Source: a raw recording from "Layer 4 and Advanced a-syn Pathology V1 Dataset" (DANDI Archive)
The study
Alpha-synuclein preformed fibrils, which seed Lewy-like aggregates, were injected into mouse primary visual cortex (V1), and neuronal calcium was imaged there in vivo months later. The collection follows layer 4 activity at 3-6 months and, in another mouse line, a later stage.

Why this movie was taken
It is one of many runs, labelled DG (read as drifting gratings), from live Scnn1a-Cre:GCaMP8s mouse 1101, 3 months after injection. The file does not say whether this mouse received fibrils or was a control. Stimulus times are not stored. Two-photon imaging of GCaMP8s, targeted mainly to layer 4 excitatory neurons; it brightens when they fire and does not label aggregates. Left: fluorescence, fixed contrast. Right: the same field as dF/F above each pixel's 30th percentile in this clip, black 0% to white +108%; fine speckle is noise, embossed edges are tissue motion, and dim pixels are damped. Frames are rigidly aligned, smoothed averages of 4 raw frames (10 Hz), 0.4 s apart; 0-59.6 s is an excerpt of a 1500-frame run. Scale is not recorded; the picture may be rotated or mirrored. It was not chosen for its content and may be uneventful.

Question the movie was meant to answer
Which labelled cells, if any, change in calcium signal during the visual stimulation run, when, where and how strongly?

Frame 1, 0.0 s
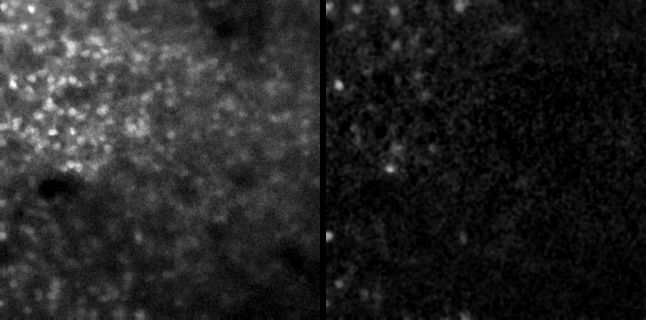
These are mostly layer 4 excitatory neurons of mouse visual cortex, the main cortical targets of visual thalamus, which pass its input on to other layers through local circuits. When one of them fires, calcium enters through voltage-gated channels and binds GCaMP8s, so its soma brightens quickly and then fades as calcium is cleared. In healthy mouse layer 4, about 90% of neurons respond to some grating, each over a fairly broad range of orientations (PMC7092962), so any one grating should drive a tuned subset; this run asks which cells respond, when and how strongly. Alpha-synuclein aggregates could weaken that drive by impairing synapses, or raise firing: layer 2/3 of somatosensory cortex was overactive, with fewer inhibitory neurons, nine months after striatal fibrils (PMC8643497). Here aggregates are unlabelled and this mouse's treatment is unknown.

At the start the network is sparsely active. Labelled somata crowd one densely packed patch and thin out into dim tissue, probably from uneven expression, depth or optical access; the dark gap bordering the patch is probably a blood vessel. Within and around the patch, only a few compact, soma-sized spots stand clearly above their own baseline, two of them strongly, while most neighbours stay near baseline, including many with bright resting fluorescence. Resting brightness therefore does not mark current firing. The raised cells probably fired recently, but without stimulus times a grating response cannot be told from spontaneous activity. Quiet in the dim tissue is weaker evidence, because low signal is damped there.

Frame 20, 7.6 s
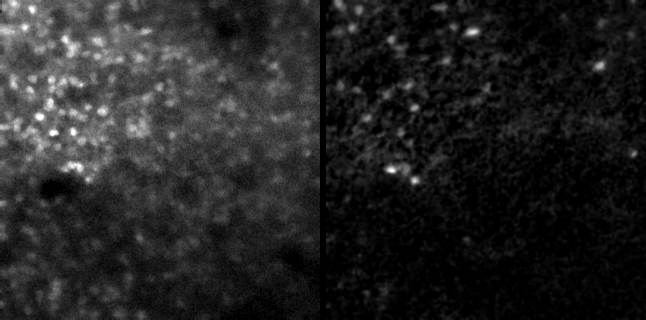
Different layer 4 neurons take turns being active, and by 5.2 s more of them are active together. The two strong cells from the start fade: the one at the patch edge settles, while the one beside the presumed vessel nears baseline by 2.8 s, rises again by 4.0 s with a neighbour, dips, and is bright again at 7.6 s. This probably reflects repeated spike bursts, with calcium cleared between them. Meanwhile a lone cell well outside the patch switches on between 1.6 and 2.4 s, is the strongest responder in the field at 2.4 s, and stays raised to about 4 s. It peaks as the surrounding signal falls, so a background change cannot explain it. A third vessel-side cell joins only by 5.2 s, so even adjacent somata keep their own timing, which argues against tissue motion as the sole cause.

Around 5.2 s, an upper pair and several scattered patch cells also rise; another cell peaks near 6.4 s, as one outside the patch begins to rise. Shared visual input or a change in arousal could recruit such a group, but chance overlap remains possible. The diffuse texture at 4.0 and 7.6 s is probably partly motion, so faint rises there count little.

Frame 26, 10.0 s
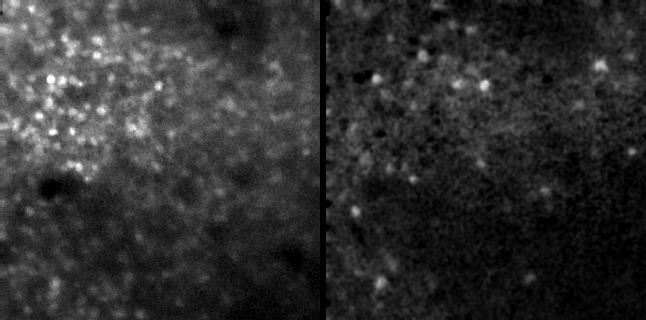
Activity passes from one set of layer 4 neurons to another, and each cell keeps its own time course. The vessel-side cells stay bright to 8.4 s, then fade over about a second, and the upper cell dims after 8.8 s. This probably means their firing has slowed or stopped while pumps and buffers clear calcium. A cell at the far edge of the field, outside the patch, brightens by 8.0 s and fades from 9.2 s. One patch cell jumps within a single 0.4 s step at 8.8 s, then declines but remains raised at 10.0 s, as expected for a brief spike burst reported by GCaMP8s.

At 10.0 s a new scattered group appears together: two cells at the patch margin, one higher up, and several in the dim tissue. Shared visual or arousal-related input could recruit them. However, embossing at 9.2–9.6 s and dark, soma-sized pits suggest tissue movement, perhaps including a focus shift, so this apparent synchrony is less secure than the 8.8 s transient.

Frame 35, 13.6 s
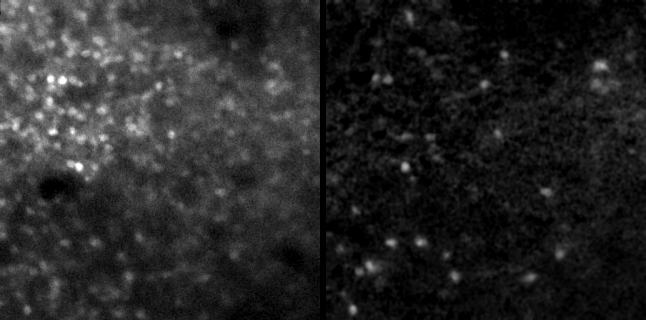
Layer 4 activity moves from one neighbourhood to another. By 11.2 s about half a dozen cells in the upper patch and its margin are active together, while the tissue beyond the presumed vessel is nearly silent. One margin cell strengthens from 10.0 to 11.2 s, which supports real firing in at least part of the group I doubted at 10.0 s. These cells then fade.

From 11.6 s a cluster beyond the vessel switches on in sequence: one cell leads, another joins strongly at 12.0 s, their neighbours join by 12.4 s, and others peak near 12.8 s. A patch cell flashes at 12.0 s, and a vessel-side cell reactivates by 12.4 s. The diffuse rise at 11.6–12.4 s could be neuropil activity or a focus shift, but it subsides while these somata stay raised, favouring calcium transients.

The cluster probably shares local or visual drive, perhaps after a stimulus change; a spontaneous event would look similar. By 13.6 s most of its cells are dimming, consistent with calcium clearance, though others nearby have just joined.

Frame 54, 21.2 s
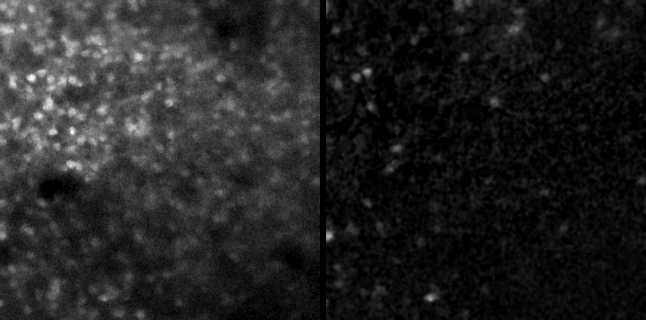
Layer 4 firing shifts again, and the widespread group from 13.6 s gives way to a smaller, mostly different set. The vessel-side cell and the bright far-side cell are much weaker by 16.0 s, as expected once firing slows and calcium is cleared. By then an upper-patch cell, one just beyond the vessel and one farther below are strongly raised.

These replacements keep different timing. The lowest cell remains raised through 21.2 s, longer than a single brief burst would readily explain, so it probably keeps firing. The upper-patch cell is weaker at 17.6 s, then strong again at 20.0 s with an adjacent neighbour. A cell nearer the vessel peaks around 17.6 s, dips, and recovers by 19.6 s, with the cell just below it rising by 20.4 s; this pair probably fires in separate bouts. By 21.2 s two modest responses appear outside the patch.

At 14.8 and 18.8 s nearly the whole field falls to or below baseline while active somata stay visible; quieter neuropil, a focus shift or a change in light level could explain this, so it is not evidence that the cells fell silent together. Successive gratings could recruit these sets, as could spontaneous activity.

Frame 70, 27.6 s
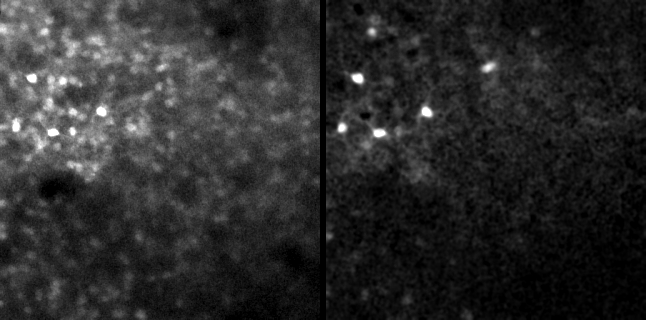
A few layer 4 neurons switch strongly on together after a quiet spell. First, a small set of patch neurons rises briefly at 21.6–22.0 s, most clearly one toward the patch's outer side, even as the surrounding signal collapses, and is gone within about a second. At 22.4–23.2 s the other earlier responders, including the long-lasting lowest cell, fall to near baseline. Field-wide dimming contributes, so this is not proof of silence. One upper-patch cell emerges at 23.2 s, is strong from 24.4 s, peaks at 27.2 s and is weaker by 27.6 s, suggesting repeated spikes rather than one brief burst. A cell beside the upper dark area is raised at 25.6 s, then fades.

By 27.6 s, four patch cells and one at the patch margin are bright, though none was clearly raised at 26.4 s. Two patch cells lead at 27.2 s and the other three follow one step later. One of the five was modestly active at 21.2 s. Their steep onset fits strong bursts driven by shared input, perhaps a grating they prefer, though a spontaneous or arousal-linked event remains possible. Surrounding signal rises too, probably partly neuropil; dark pits and blurred neighbours suggest a focus shift, but that alone poorly explains such large, selective rises.

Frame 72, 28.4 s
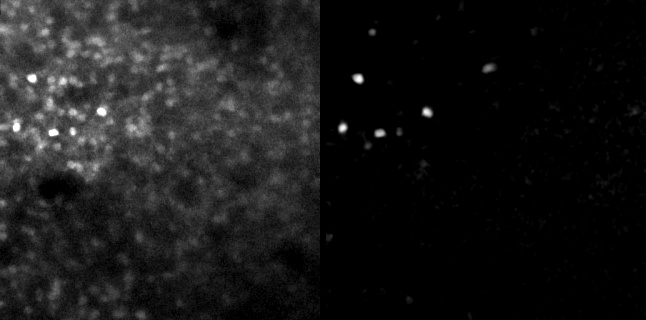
The same four layer 4 patch neurons still hold high calcium at 28.4 s, while the diffuse signal around them collapses by about a quarter. The surrounding tissue drops from slightly raised at 27.6 s to near or below baseline, and the dark pits are gone by 28.0 s, yet these somata stay sharp and bright. That strengthens the case for real firing in these cells over a focus artefact. The background fall is probably neuropil quieting mixed with a focus or light-level change, since it spans nearly the whole field.

The margin cell and the upper-patch cell active since 23.2 s weaken most clearly, but only about as much as the tissue beside them, so their dimming does not by itself show that firing has slowed. The four patch cells fall much less than their surroundings; the lowest of them dims most, though clipping at the top of the scale could hide early decay in the others. Calcium in these four therefore probably remains high, with spiking either continuing or only just ended. No new strong responder joins.

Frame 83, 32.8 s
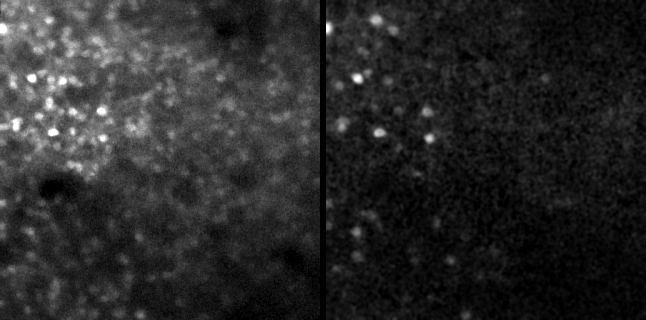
The shared event breaks up, and layer 4 firing passes mostly to other cells. Three of the four patch responders fade through 29.2–30.0 s, as expected when firing slows and calcium is cleared. The fourth, toward the top of the patch, stays strongly raised to 32.8 s, longer than one brief burst readily explains, so it probably keeps spiking.

A neighbour just below one fading responder is faint at 29.2 s, peaks around 30.4–31.2 s, then declines. A mid-patch cell and one beyond the vessel rise by 30.0 s and fade sooner, while another far-side cell strengthens by 31.2 s. By 32.8 s two of the earlier responders have partly recovered, most convincingly the lowest, whose rise began before the background brightened. Cells at the patch's upper end also flare.

This staggered order suggests changing synaptic drive, perhaps successive gratings, or spontaneous activity. The diffuse rises at 30.4 and 32.8 s may be neuropil or focus, so faint cells then count little.

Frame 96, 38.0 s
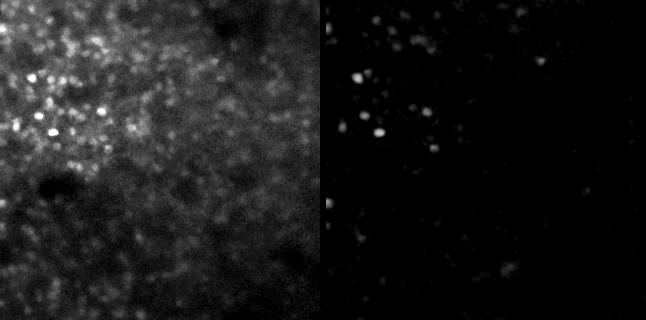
A core of layer 4 patch neurons keeps firing while other cells around it hand over. Two cells stay strongly raised at every time seen from 32.8 to 38.0 s, and two others stay moderately raised. They remain clear when the surrounding signal collapses at 34.4 and 38.0 s, so focus or light changes alone do not explain them. One brief burst would decay within this time, so these cells probably spike repeatedly under continuing synaptic drive.

Other cells change on their own schedules. The lower-margin patch cell fades in stages and is nearly gone by 38.0 s, while a neighbour just below it emerges around 37.2 s and strengthens. Another patch cell switches on between 35.2 and 36.4 s, alongside a cell outside the patch that is clearest near 37.2 s. Upper-end cells are bright until 35.2 s, then weaken as adjacent ones rise.

Persistent and changing responses could reflect different tuning to successive gratings, but spontaneous or arousal-linked firing remains possible. The 35.2 s brightening is partly background.

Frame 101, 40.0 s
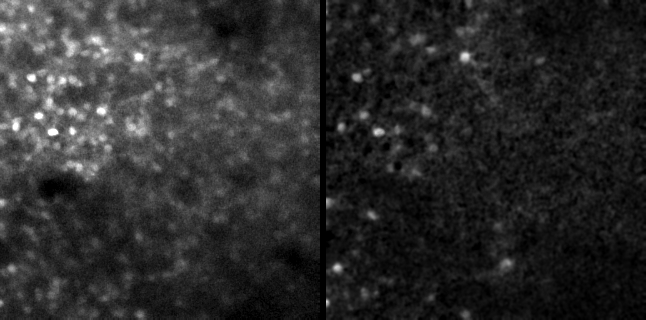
Most of the persistent layer 4 core winds down, while one neuron keeps firing and others join. The core cells dim with the field-wide fall at 38.4–38.8 s, which is probably partly focus, light level or neuropil. By 40.0 s the surrounding signal is higher than at 38.0 s, yet most of these somata, including one of the two strongest, remain weaker. That suggests slower firing and calcium clearance. The other strongest cell regains brightness by 39.6 s and probably still spikes.

A neuron at the patch's upper margin jumps from little signal at 39.6 s to strong at 40.0 s, as a brief spike burst would produce. A faint streak runs away from it, perhaps a dendrite, but part of it seems to precede the flash. Beyond the vessel, two cells rise by 39.6 s and another strengthens by 40.0 s.

A new grating or spontaneous activity could recruit this set. Dark pits return with the diffuse brightening, suggesting a focus shift, so only the compact, strong rises are convincing.

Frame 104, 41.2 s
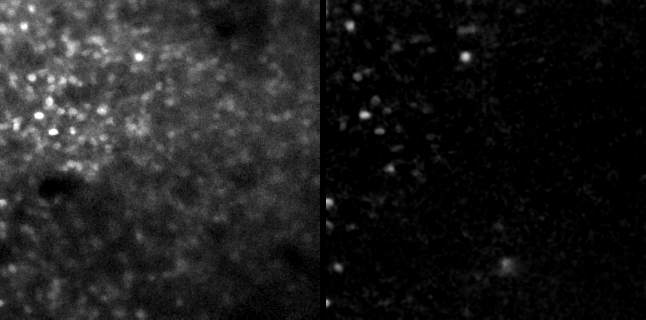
Layer 4 firing narrows to a smaller set as the surrounding signal collapses across the field. The upper-margin neuron that switched on at 40.0 s brightens further at 40.4–40.8 s and only starts to dim by 41.2 s, so it probably fired a short train of spikes. The streak beside it is gone by 40.8 s while its soma is still bright, making my dendrite suggestion unlikely.

The brightest patch neuron at 40.0 s, probably the core cell I thought was still spiking, now declines steadily, while its neighbour just above strengthens by 40.4 s and stays high. These opposite courses are hard to explain by focus or light level alone. A vessel-side cell and one above it rise at 40.4 s and then weaken; because dark pits vanish at the same step, focus may contribute to that onset. A cell at the patch's outer edge emerges by 40.8 s and strengthens against the falling background, supporting real firing.

Beyond the vessel, some responders fade, probably as calcium clears.

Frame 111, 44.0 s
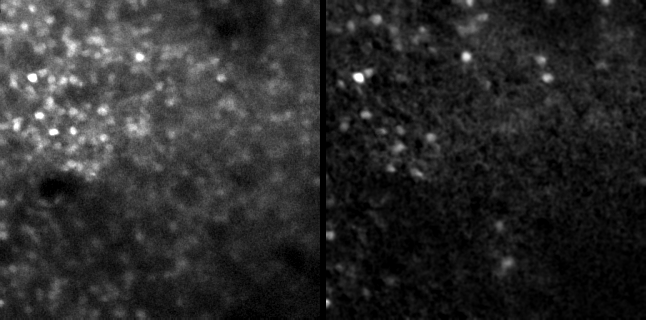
Layer 4 quiets, then recruits a new scattered set within less than a second. Through 42.4 s several earlier responders fade: the core cell's surviving neighbour weakens to 42.0 s, then partly recovers by 42.8 s, and a far-side cell at the field edge is nearly gone as another just below it takes over by 43.2 s.

Between 42.4 and 42.8 s, in a single step, one patch neuron, already modestly raised, jumps to very high calcium and holds it to 44.0 s, probably through a strong or repeated burst. A cell well outside the patch rises in the same step, and its neighbour strengthens more slowly, clearly by 44.0 s. Lower-patch cells join in turn, one by 43.6 s and others by 44.0 s. A shared drive, such as a new grating or arousal, could recruit such separated cells. Diffuse signal rises too, so the faint additions are less certain.

The upper-margin neuron dims only modestly and recovers by 44.0 s, so my "short train" at 41.2 s was too brief; it probably kept firing or fired again.

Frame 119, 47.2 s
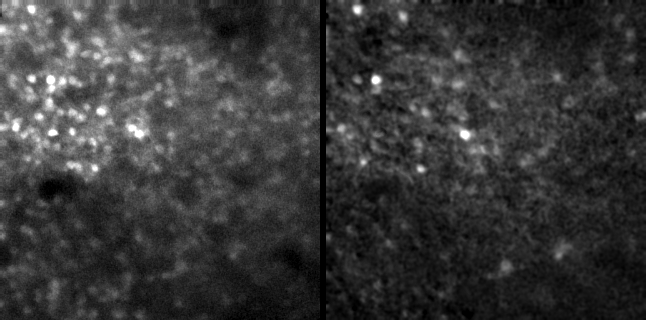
Layer 4 firing passes from the set recruited at 43.2–44.0 s to a new one, often between close neighbours. The very bright patch neuron holds to 44.4 s, then weakens in stages as its firing probably slows and calcium clears. Between 44.4 and 45.2 s the cell beside it jumps from little signal to very high calcium and stays there to 47.2 s, probably through repeated spikes. Opposite courses in such close cells argue against focus or light level as the cause.

Others follow their own timing. A patch-edge cell peaks near 45.2 s and fades, one beside the vessel peaks around 46.0 s and declines, and one at the patch's outer margin emerges at 46.0 s and is strong by 46.8 s. The upper-margin neuron's compact signal gives way to a weaker blur by 45.2 s, and the outside pair fades.

Changing gratings or spontaneous activity could produce this sequence. Diffuse signal and dark pits return at 47.2 s, so faint new rises there are uncertain.

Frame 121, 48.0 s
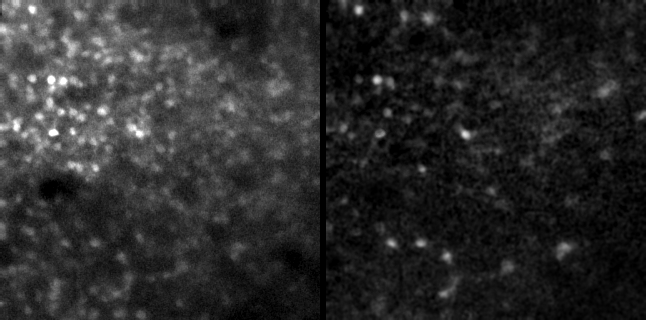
A group of layer 4 neurons beyond the presumed vessel switches on together as the strongest patch cells begin to quiet. Between 47.2 and 47.6 s four of these neurons rise from near baseline, and a fifth, already modestly active, strengthens. The same four also rose together at 12.0–12.8 s, and at no time between, so this small set recurs; the other cells of that earlier cluster stay near baseline. All five remain compact and raised at 48.0 s while the surrounding signal falls, as expected if they fired spike bursts and their calcium has not yet cleared. Shared visual drive could recruit them twice, as could a spontaneously reactivated assembly. Because the background brightened and somata showed dark pits on both occasions, a similar small focus shift could sharpen their apparent synchrony.

The two brightest patch neurons hold to 47.6 s and dim by 48.0 s, the lower-patch cell fades earlier, and a cell at the patch's outer side appears at 47.6 s but is weaker one step later. By 48.0 s a close neighbour of one dimming cell rises with two mid-patch cells, an upper-margin cell and one well outside the patch. The mid-patch rises are modest, and the ring-like one could partly reflect motion.

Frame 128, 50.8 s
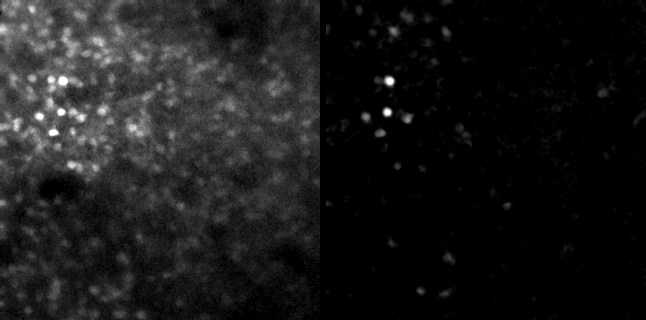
Layer 4 firing concentrates in the patch, recruited in two steps. By 48.4 s one cell of a close pair jumps to very high calcium and holds it to 50.8 s, probably through repeated spikes, while its neighbour fades. The margin cell also declines, and most of the group beyond the vessel fades by 48.8 s, consistent with a brief burst followed by calcium clearance.

Between 48.8 and 49.6 s a mid-patch neuron, already modestly raised, becomes very bright together with a cell on either side of it. A cell near the vessel rises more weakly, as do two outside the patch. A new grating could recruit this set, as could spontaneous activity. The surrounding signal collapses at 50.4 s and most of these recruits weaken, but the two strongest neurons stay bright, so a background change cannot explain them.

The ring-like cell stays raised throughout, making motion a less likely explanation than I suggested at 48.0 s.

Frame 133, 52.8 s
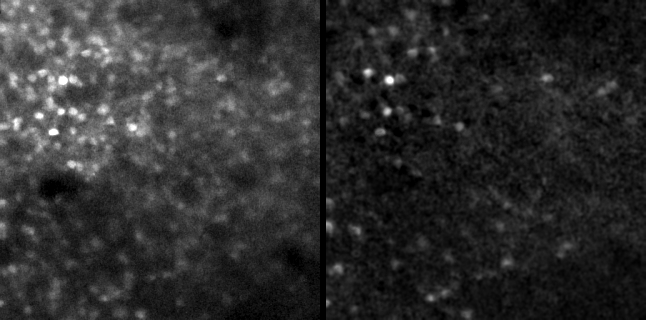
One layer 4 patch neuron keeps firing while the rest of its group winds down and a few new cells join slowly. The strongest neuron has held very high calcium since 48.4 s, too long for one brief burst, so it probably still spikes repeatedly, although clipping could hide modest decay. The mid-patch neuron below it holds to about 51.6 s, then weakens to 52.8 s, and the two cells flanking it fade in stages. Because the surrounding signal rises meanwhile, these declines probably reflect slower firing and calcium clearance. The lower cell of the group changes little.

A close neighbour of the strongest neuron emerges by 51.6–52.0 s and strengthens to 52.8 s, as does a cell well outside the patch; a patch-edge cell rises to 52.4 s. Their gradual build-up suggests spikes accumulating under growing drive, visual or spontaneous. Dark pits return with the diffuse brightening, perhaps through a focus shift, so the fainter rises at 52.8 s remain uncertain.

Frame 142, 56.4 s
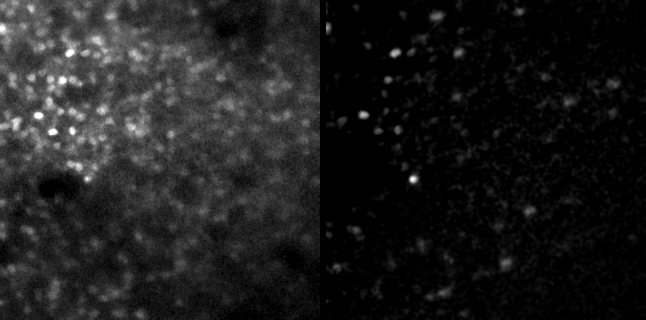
The layer 4 neurons that dominated the patch wind down, and a different set takes over in two steps. The strongest neuron, bright since 48.4 s, weakens in stages from 53.6 s, as do the mid-patch cell below it and its recently recruited neighbour. This probably reflects slower firing and gradual calcium clearance. The cell on its other side rises briefly at 54.0 s, while the group's lower cell stays moderately raised and dims only late.

A vessel-side neuron, near baseline at 54.4 s, is bright by 55.2 s, brighter at 56.0 s and still strong at 56.4 s, probably through repeated spikes. A cell beyond the vessel peaks near 55.2 s and fades. Between 55.2 and 56.0 s a patch cell and two upper cells then switch on. They stay distinct when surrounding signal collapses at 56.4 s, supporting real firing over a background change. A new grating could drive this second step, as could spontaneous activity. The patchy upper glow at 54.0 s is probably partly motion.

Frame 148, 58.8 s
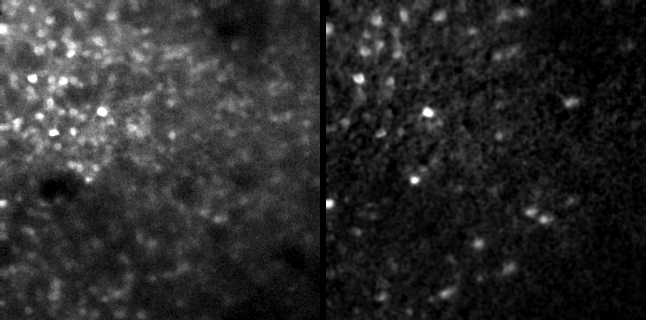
Layer 4 firing is renewed in two steps, while one neuron keeps going throughout. The vessel-side neuron, bright since 55.2 s, stays strongly raised to 58.8 s, longer than one brief burst readily explains, so it probably spikes repeatedly. Its neighbour rises only briefly around 57.2 s, which argues against focus as the reason for the sustained signal. Most patch cells active at 56.4 s fade in stages, consistent with slower firing and calcium clearance.

At 57.2 s a cell outside the patch and one at the field edge below the vessel jump from near baseline, and a distant cell strengthens. The first fades by 58.8 s, but the other two stay raised. Then, between 58.4 and 58.8 s, two patch neurons become very bright in a single step, as strong spike bursts would produce. Several upper-patch cells and a few beyond the vessel rise with them, more modestly. A new grating could recruit this scattered set, as could spontaneous or arousal-linked activity; embossing at 58.8 s makes the fainter rises less certain.

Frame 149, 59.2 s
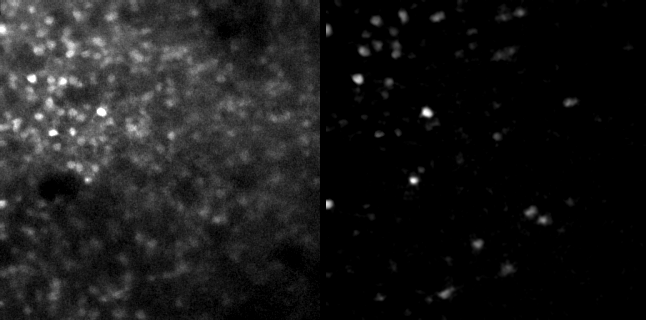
The layer 4 cells recruited at 58.4-58.8 s still hold raised calcium, while the diffuse signal between them collapses by about a fifth across nearly the whole field in one 0.4 s step. The two very bright patch neurons and the sustained vessel-side neuron stay compact and strong, falling far less than the tissue around them. So do the cells beyond the vessel remain visible, though most look dimmer, roughly in step with the background. That shared drop, probably neuropil quieting mixed with a focus or light-level change, says little about firing; the upper of the two patch neurons looks dimmer than its partner, but the partner is at the display limit, so their decays cannot yet be compared.

The modest upper-patch responders I called less certain at 58.8 s remain distinct somata now that the embossing is gone, so most were probably real. The hazy streaks near them largely vanish and were more likely neuropil or motion than dendrites.

No new strong responder joins. Across this excerpt, sparse, changing subsets fire, but without stimulus times neither grating tuning nor any synuclein effect can be assigned.

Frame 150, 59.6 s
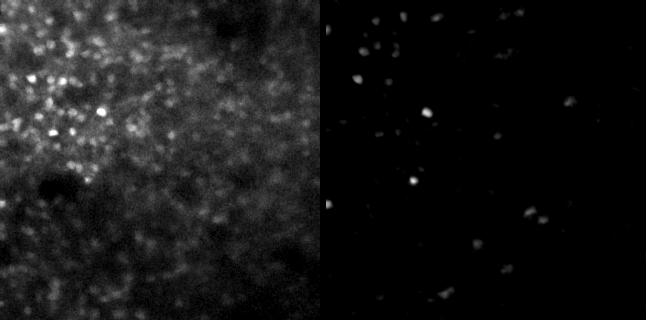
The layer 4 cells recruited at 58.4-58.8 s are mostly losing signal together, and no new strong responder joins. Of the two brightest patch neurons, the upper one dims clearly for a second step and its partner begins to dim but stays strong. Since 58.8 s both have fallen less than the tissue around them, about 20% and at least 12% against 26–29%, so their decline alone does not show that either has stopped firing; the upper cell drops slightly more than its surroundings in this last step, which at most hints at clearance. The vessel-side neuron also remains bright, about 4 s after it switched on, so it probably received further spikes along the way.

The weaker upper-patch cells and those beyond the vessel fade but stay distinct, roughly in step with the background. Calcium clearance may contribute, but a focus or light-level change could account for most of their decline. Several patch cells with very bright resting fluorescence show almost no rise, again separating resting brightness from current firing. The excerpt ends before these transients finish, so their full durations remain unknown.

